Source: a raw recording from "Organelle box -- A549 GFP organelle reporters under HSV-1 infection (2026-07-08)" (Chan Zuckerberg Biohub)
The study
Live A549 human lung adenocarcinoma cells, each well carrying one GFP-tagged organelle marker, are filmed uninfected or with mCherry-tagged herpes simplex virus 1 (HSV-1) at MOI 3. Here the marker is SEC61B (endoplasmic reticulum) and virus was added. Panels show one field: top left, GFP-SEC61B, maximum projection that may not span the whole cell depth; top right, label-free phase reconstructed from brightfield, one plane; bottom left, virus mCherry, which fills infected cells, one plane; bottom right, Hoechst (DNA), one plane. Spinning-disk confocal, 0.351 µm per pixel.

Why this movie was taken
It is one of 32 infected fields (wells B1, C1) filmed with this marker, alongside 18 uninfected fields (wells A1, D1), in a collection that follows organelles with and without infection. It was not chosen for what it shows. There are only 7 frames, at 0, 3, 6, 9, 12, 15 and 18 h after virus addition, so cells can move, divide or detach unseen between frames. Contrast is fixed, with gamma 0.7; the brightest parts can saturate. Bleaching, drift and focus are uncorrected.

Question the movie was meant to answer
Do the ER marker, cell shape, nuclear DNA stain and viral mCherry signal change over 18 h after virus addition, and if so when and in which cells?

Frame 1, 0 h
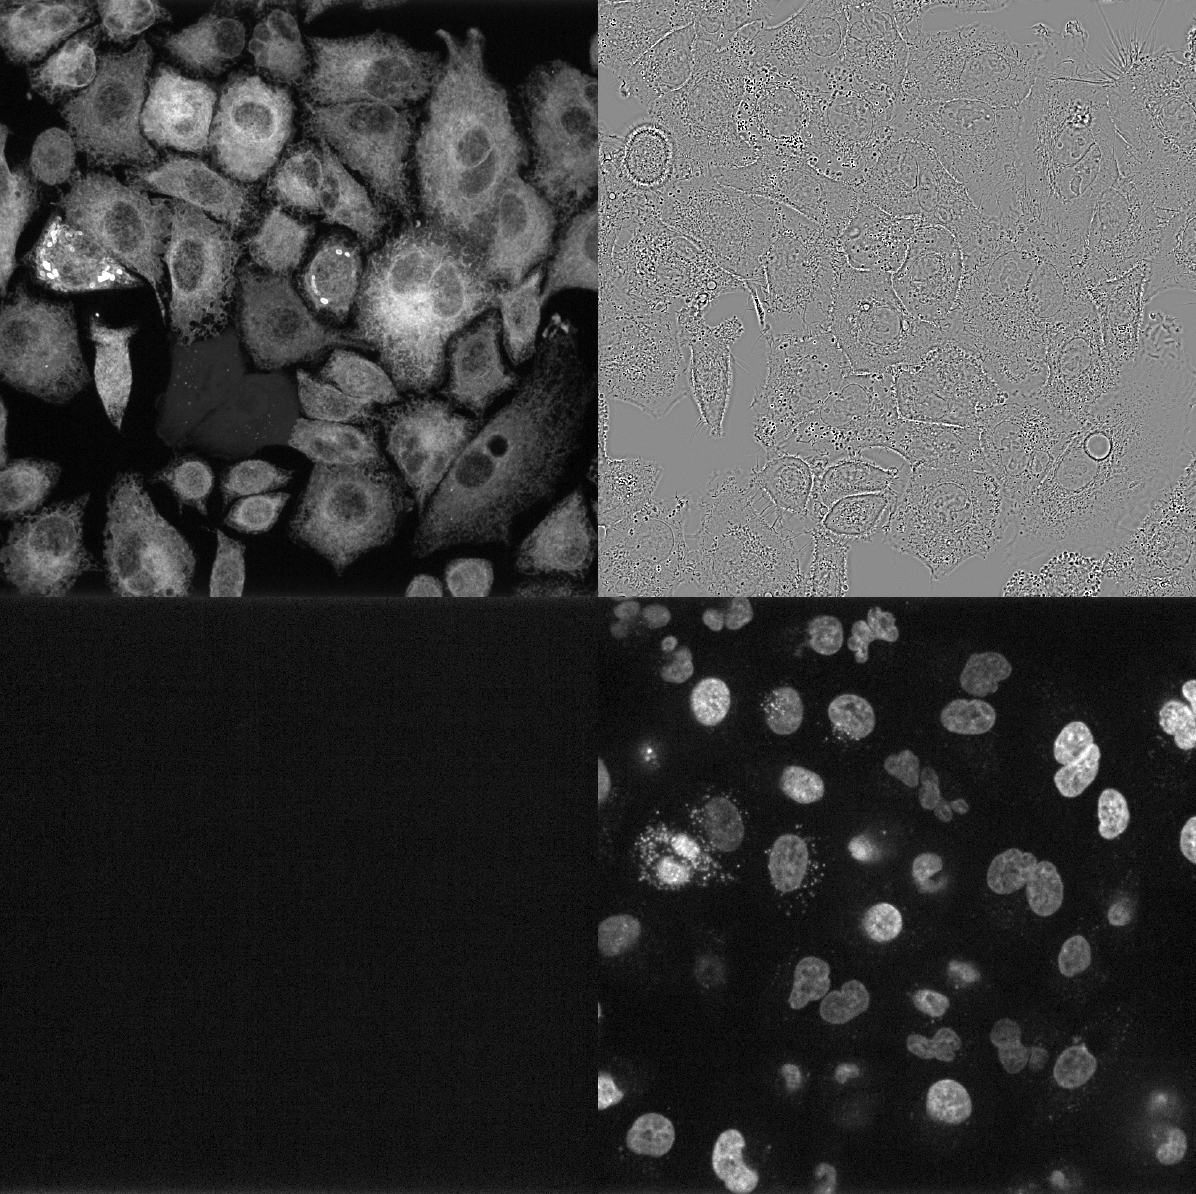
The endoplasmic reticulum (ER) of these A549 cells is a continuous membrane system running from the nuclear envelope into sheets and tubules. SEC61B belongs to the Sec61 translocon, which feeds new secretory and membrane proteins into it. HSV-1 depends on this system: in other work, its genome enters the nucleus, viral genes are expressed in waves, glycoproteins are made at the ER, and new capsids bud through the inner nuclear membrane. The experiment asks whether ER, nuclei and cell shape change as infection proceeds, and whether those changes follow viral mCherry.

At 0 h no cell shows mCherry above background, as expected before viral gene expression; this cannot tell us which cells have already bound virus. Most cells are flat and spread, with SEC61B dense around the nucleus, thinning to a lacy periphery. Hoechst shows mostly smooth-edged nuclei with textured chromatin, some lobed or paired.

The population is already uneven. SEC61B levels vary widely, and one dim patch with two nuclei barely expresses it. Two cells hold very bright SEC61B clumps; one also has bright nuclei amid Hoechst-positive cytoplasmic specks, probably a stressed or dying cell. A few cells are rounded. These features precede any detectable infection, so later ones like them cannot automatically be credited to virus.

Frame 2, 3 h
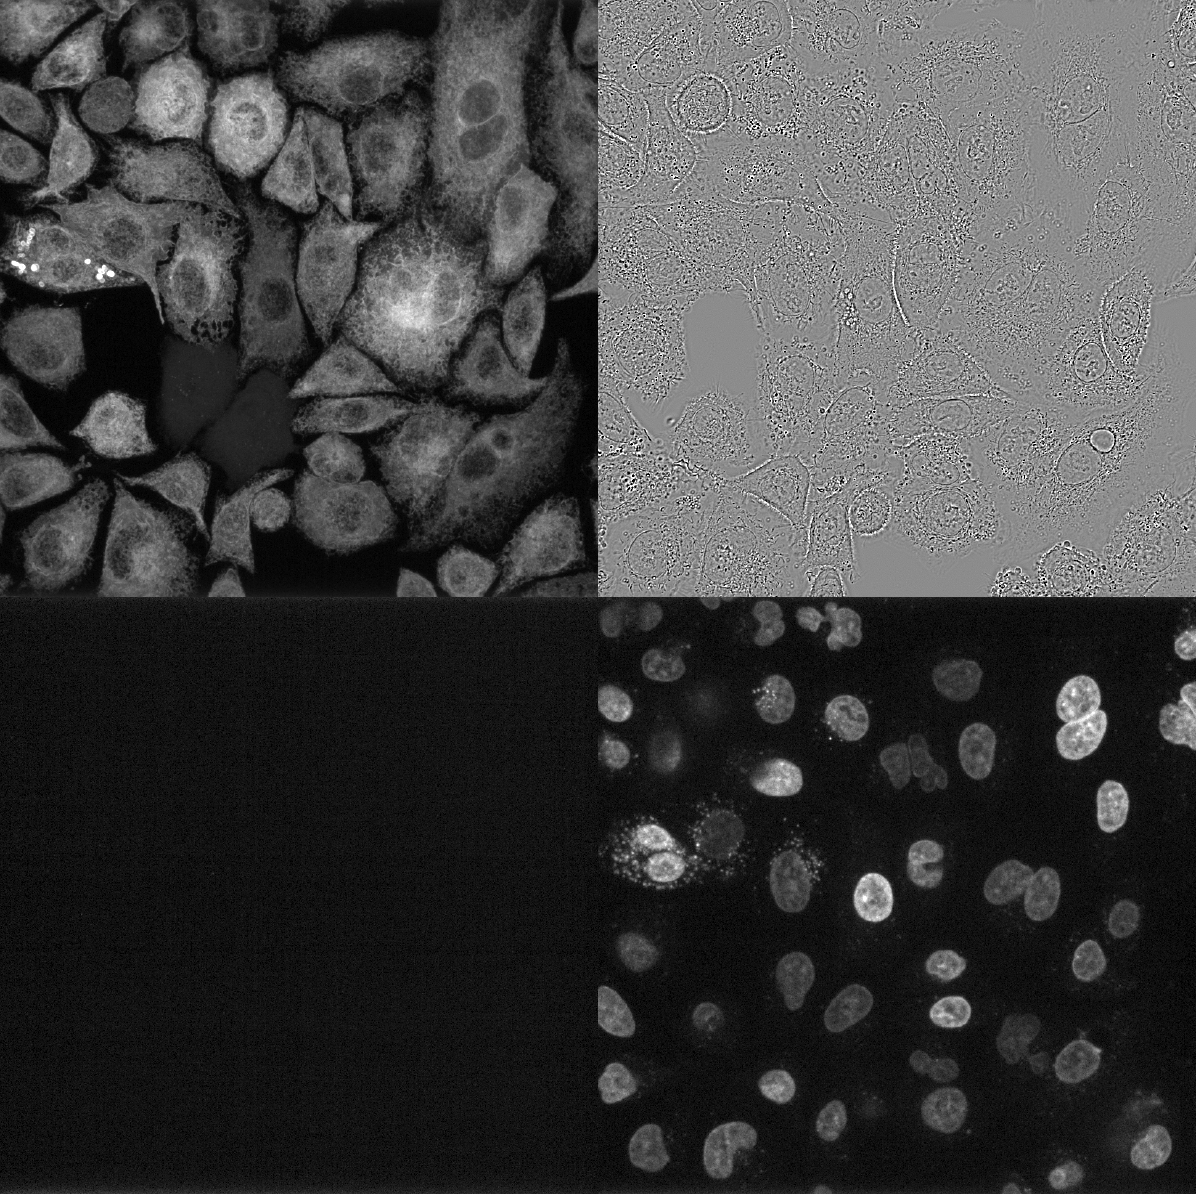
No cell yet shows viral mCherry above background, so any infection is still below what this reporter can reveal. In other work HSV-1 reaches the nucleus and starts immediate-early transcription within a few hours, but a fluorescent viral product must also accumulate and mature. The ER keeps its perinuclear density and lacy edge, and Hoechst shows mostly smooth, textured nuclei, with no consistent change across the field.

The visible activity is ordinary adherent-cell behaviour: cells shift and reshape, and the spindle-shaped cell beside the gap has probably become the broader, angular one now nearby. The dim SEC61B patch is now clearly two abutting cells, rather than possibly one binucleate cell.

The brightest clumped cell has survived and flattened, with two intact nuclei and fewer, partly ring-shaped SEC61B bodies, which weakens the earlier suggestion that it was dying. The second clumped cell, apparently identified by its notched nucleus, has lost its bright bodies, perhaps through dispersal or turnover. Neither change can be tied to virus.

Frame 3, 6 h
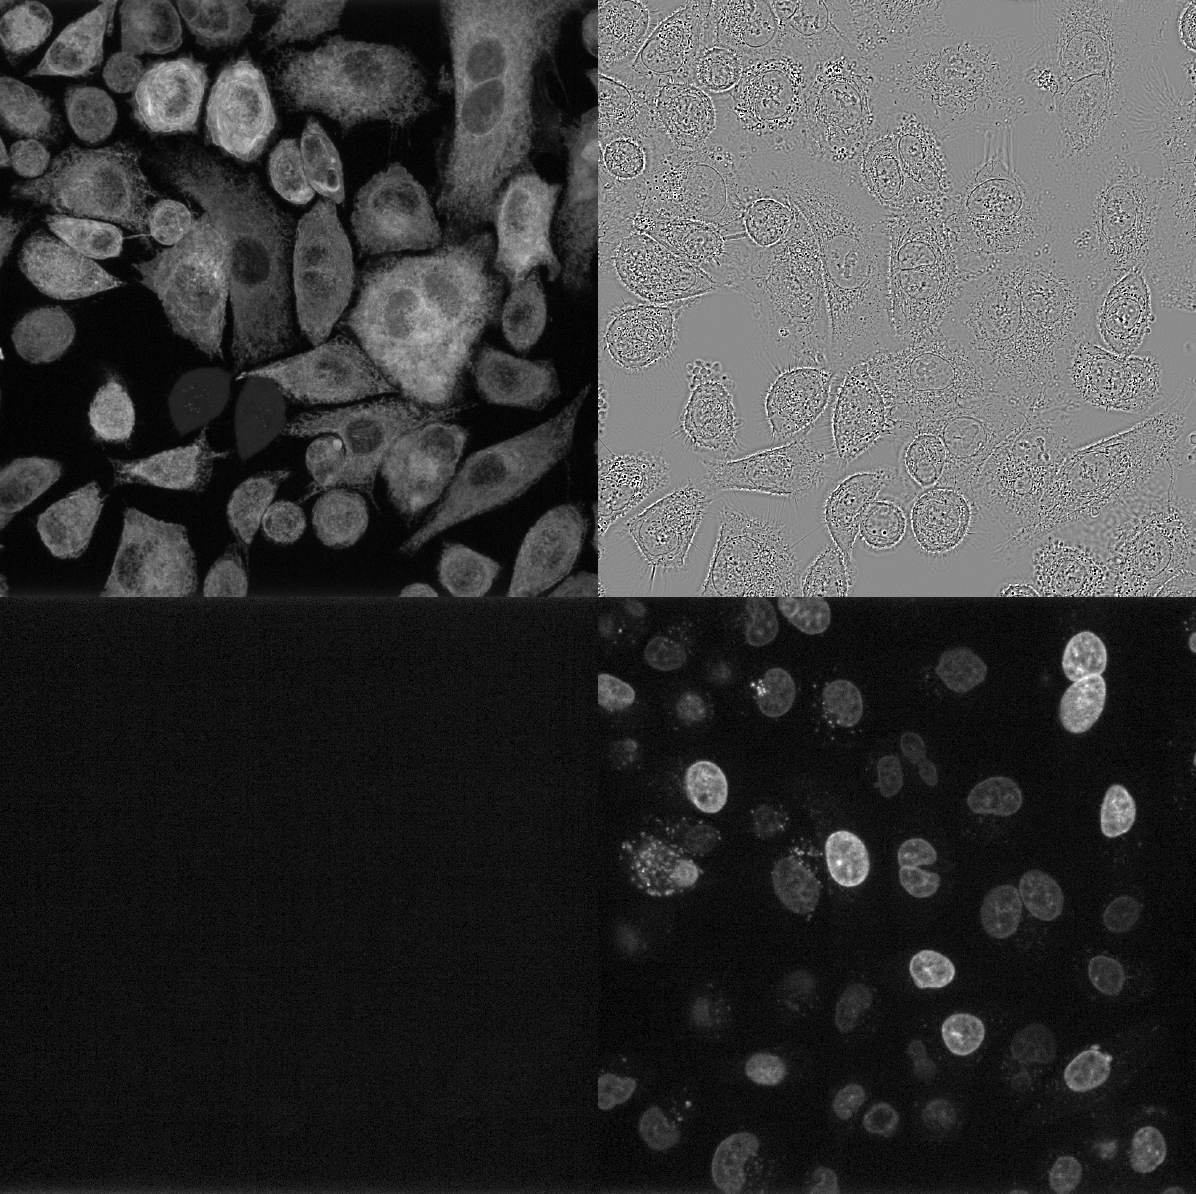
Many cells have begun to pull in their edges, the first field-wide change: SEC61B-covered area falls from about 83% of the field at 3 h to 69%. Broad cells become compact or spindle-shaped and some fully round, opening gaps between neighbours; one contracted cell leaves straight, thin strands in phase that are probably retraction fibres. The two SEC61B-poor cells shrink and separate. The newly rounded cells show no condensed mitotic chromosomes, so this is probably loss of spreading and adhesion. Some of their nuclei look dim, perhaps lifted out of the Hoechst plane.

Three uninfected fields filmed the same way keep spreading over this interval, so imaging stress alone is an unlikely cause. In other work HSV-1 causes early rounding, and here it precedes clear mCherry. At most a trace near the noise lies over one small round cell, whose Hoechst signal forms a ring around a dim centre, possibly an early replication compartment.

The ER contracts with the cells: the large binucleate cell loses much of its lacy margin and fills more evenly with SEC61B. Thicker cells stack more ER in projection, so this need not mean more protein. The speck-filled cell apparently persists without its bright SEC61B bodies.

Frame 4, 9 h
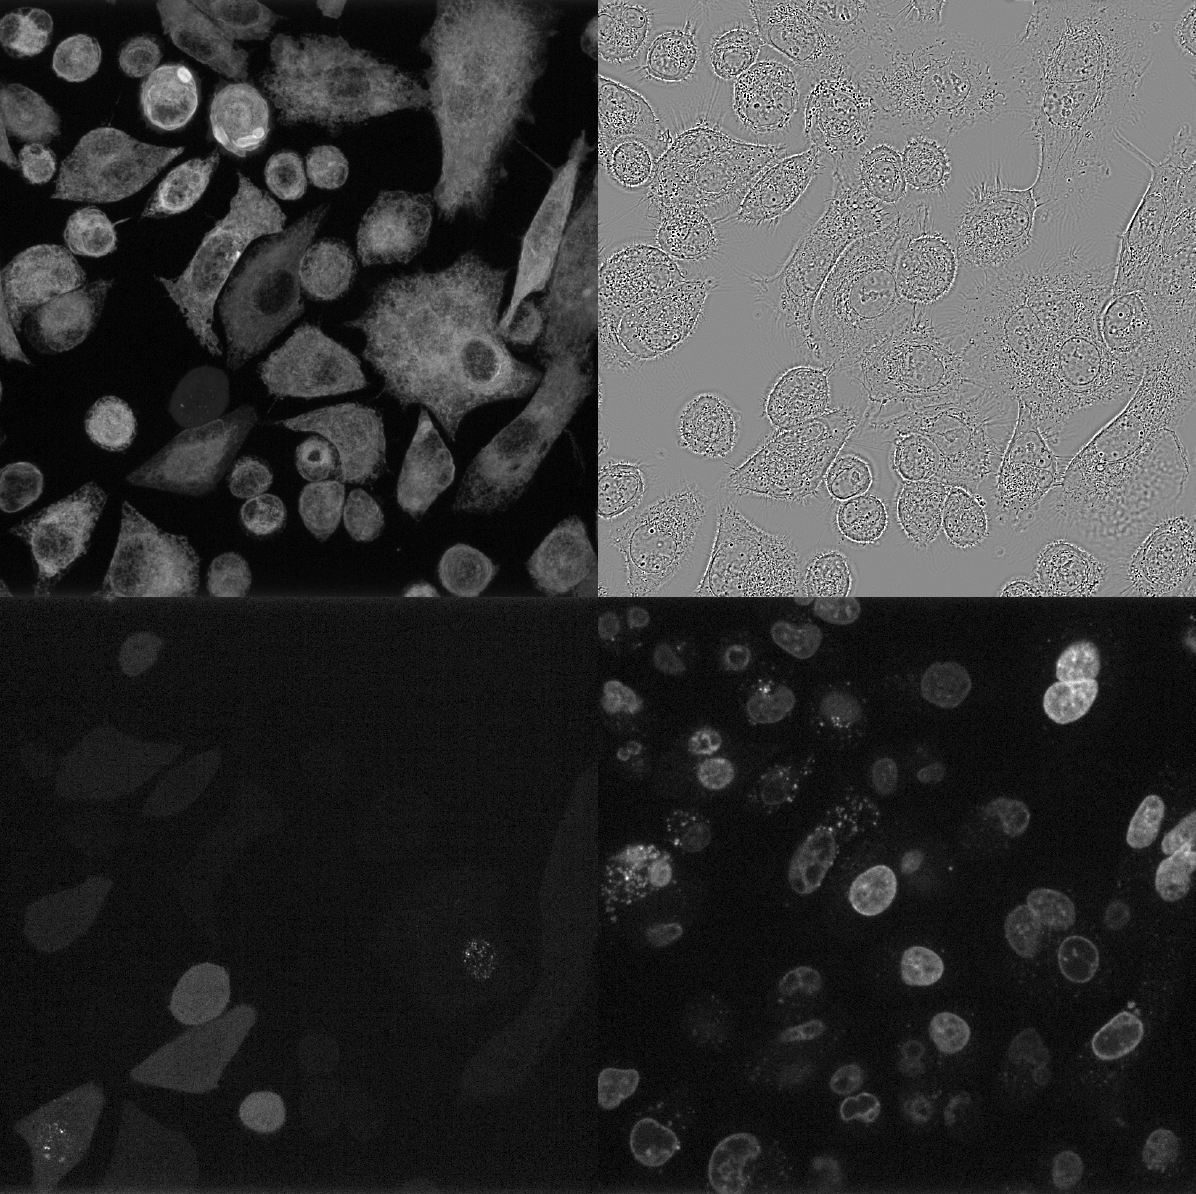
Viral gene expression has now crossed the reporter's detection threshold. mCherry fills a subset of cells to very different degrees, strongest in one SEC61B-poor cell, its angular neighbour and a small round cell, so infection is advancing asynchronously. Several positive cells have Hoechst signal pushed into a thin rim around a dim interior; in other work, expanding HSV-1 replication compartments displace host chromatin this way (PMC6832731). Two of these nuclei also hold mCherry puncta of unknown identity.

Neighbouring cells have probably also begun to fuse. The angular cell lies where the second SEC61B-poor cell and a SEC61B-rich triangular cell were separate at 6 h; it now has two nuclei, one even mCherry fill and intermediate SEC61B with a dim margin. Likewise a small cell that abutted the large binucleate cell is gone, and a third, punctate nucleus ringed by SEC61B lies inside that cell, which is faintly mCherry-filled throughout. A spindle cell and the broad cell at the field edge, apart at 6 h, also share one outline. In other work HSV glycoproteins gB, gD and gH/gL suffice to fuse cells (PMC10892784); close overlap remains possible.

Shape follows mCherry poorly: some positive cells stay spread while many round cells are dark. The binucleate cell has re-extended a lacy margin. Two rounded, mCherry-dark cells acquired bright SEC61B bars; similar bodies occur in mitotic cells of uninfected wells, so they need no virus.

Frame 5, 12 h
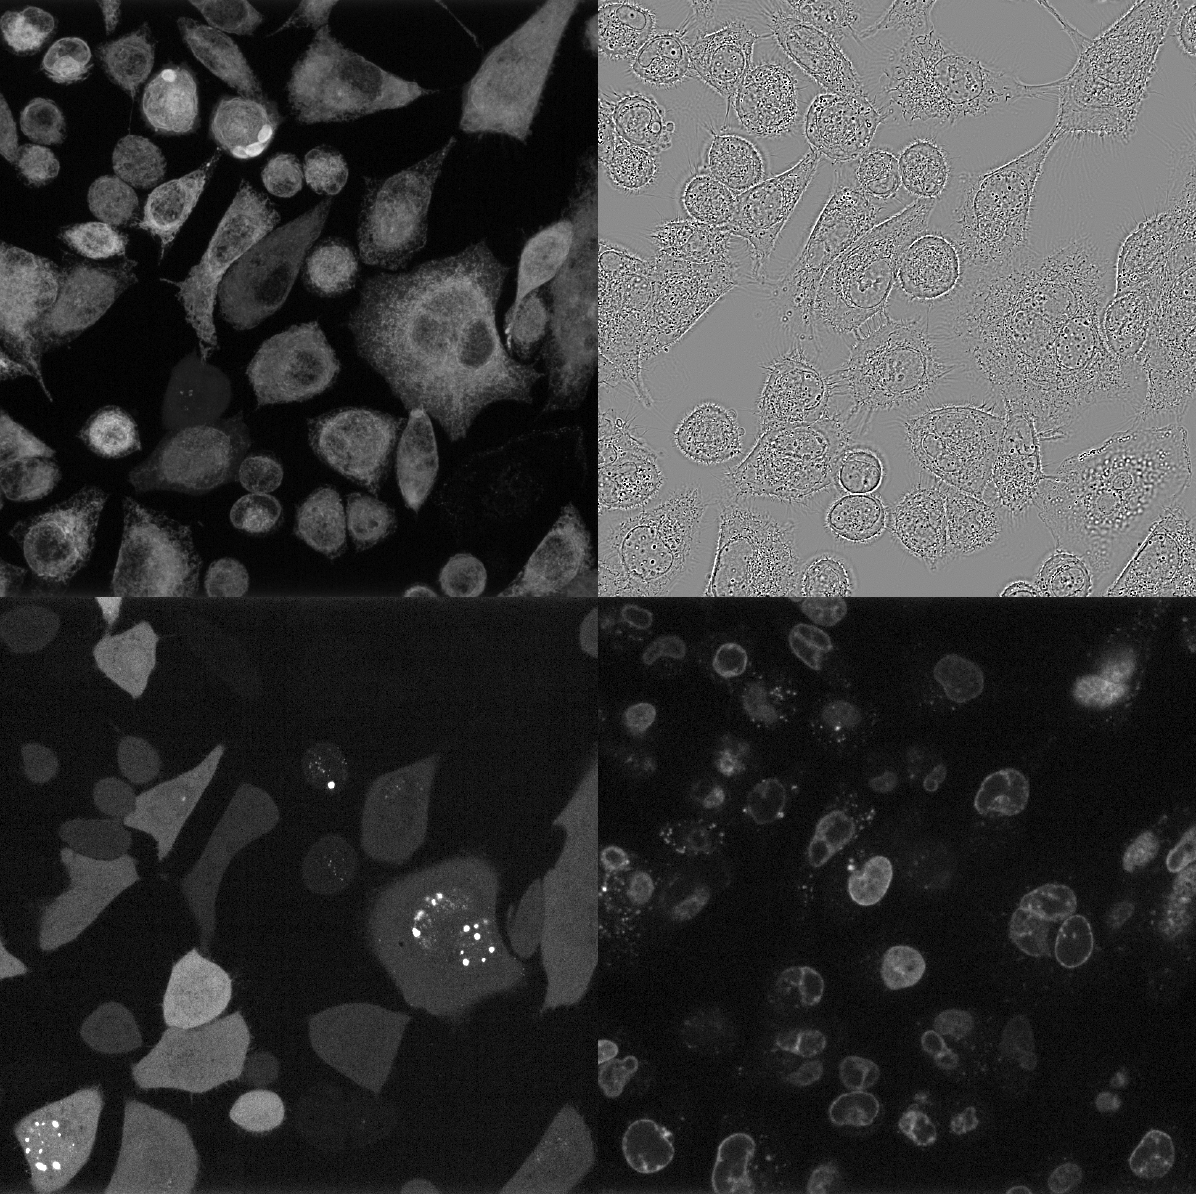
Detectable infection now extends to most cells as viral gene expression accumulates asynchronously: earlier positive cells brighten and many dark ones now fill with mCherry. More nuclei have Hoechst-positive chromatin at the rim around a dim interior, consistent with expanding replication compartments.

Nuclear mCherry puncta have become larger and brighter, probably by growth or merging. In the large multinucleate cell they now occupy the neighbouring nuclear region too, and mCherry fills its cytoplasm much more strongly. This favours a shared cytoplasm and viral product reaching more than one nucleus, though separate infections remain possible. The angular two-nucleus cell also keeps one even mCherry fill. A shared outline alone is not proof of fusion, however: a broad positive cell with two nuclei at 9 h is apparently now two separate round cells.

The ER stays a network in the multinucleate cell, but the bright SEC61B ring around its first punctate nucleus has faded. Positive cells are not uniformly collapsing: one rounded cell has re-spread as its mCherry appeared. Conversely, the two cells with SEC61B bars remain mCherry-dark, as the bars thicken in one and shrink in the other, and a large cell with two bright nuclei retracts without detectable mCherry. Shape and these bars still do not track the reporter.

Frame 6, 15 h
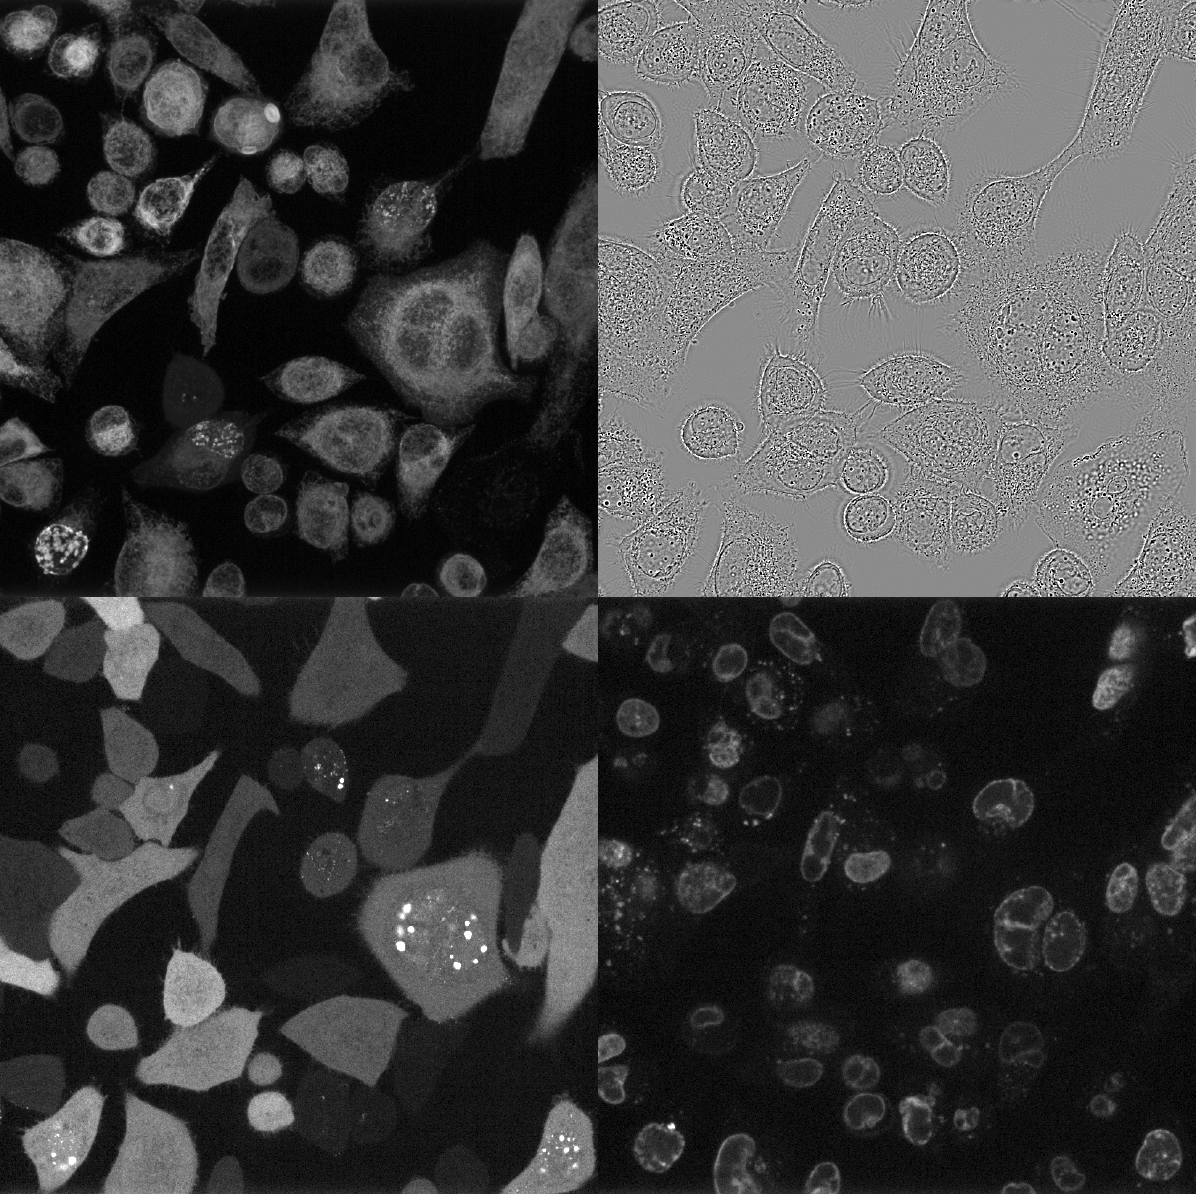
Infected cells are now remodelling the ER at the nucleus while viral expression keeps rising. In three mCherry-positive cells (the angular cell, one above the multinucleate cell, one punctate cell at the field edge), SEC61B gathers into many bright bodies over the nucleus; in the angular cell they cover only one of its two nuclei. The edge cell also loses most of its peripheral ER signal, suggesting redistribution. They may be nuclear-membrane infoldings or stacked perinuclear ER; in other work HSV-1 capsids bud through the inner nuclear membrane, and virions pile up in its invaginations when release is impaired (PMC8146395), but the projection cannot place these bodies inside the nucleus. They are not simply the mCherry puncta: the angular cell has SEC61B bodies without obvious mCherry ones, and the multinucleate cell the reverse, with SEC61B rings brighter around its nuclei again.

Cells also continue to join. A broad cell that had one nucleus and almost no mCherry at 12 h now has two nuclei and an even mCherry fill, so it has probably fused with a positive cell, unless one slid over it. The retracting cell with two bright nuclei is now linked by an mCherry-filled bridge to the brighter cell above the multinucleate one, so its first mCherry may have been received rather than made; its retraction came earlier.

Another, still-dark cell rounds up on retraction fibres. SEC61B bars vanish from one cell and shrink in another, so they are reversible.

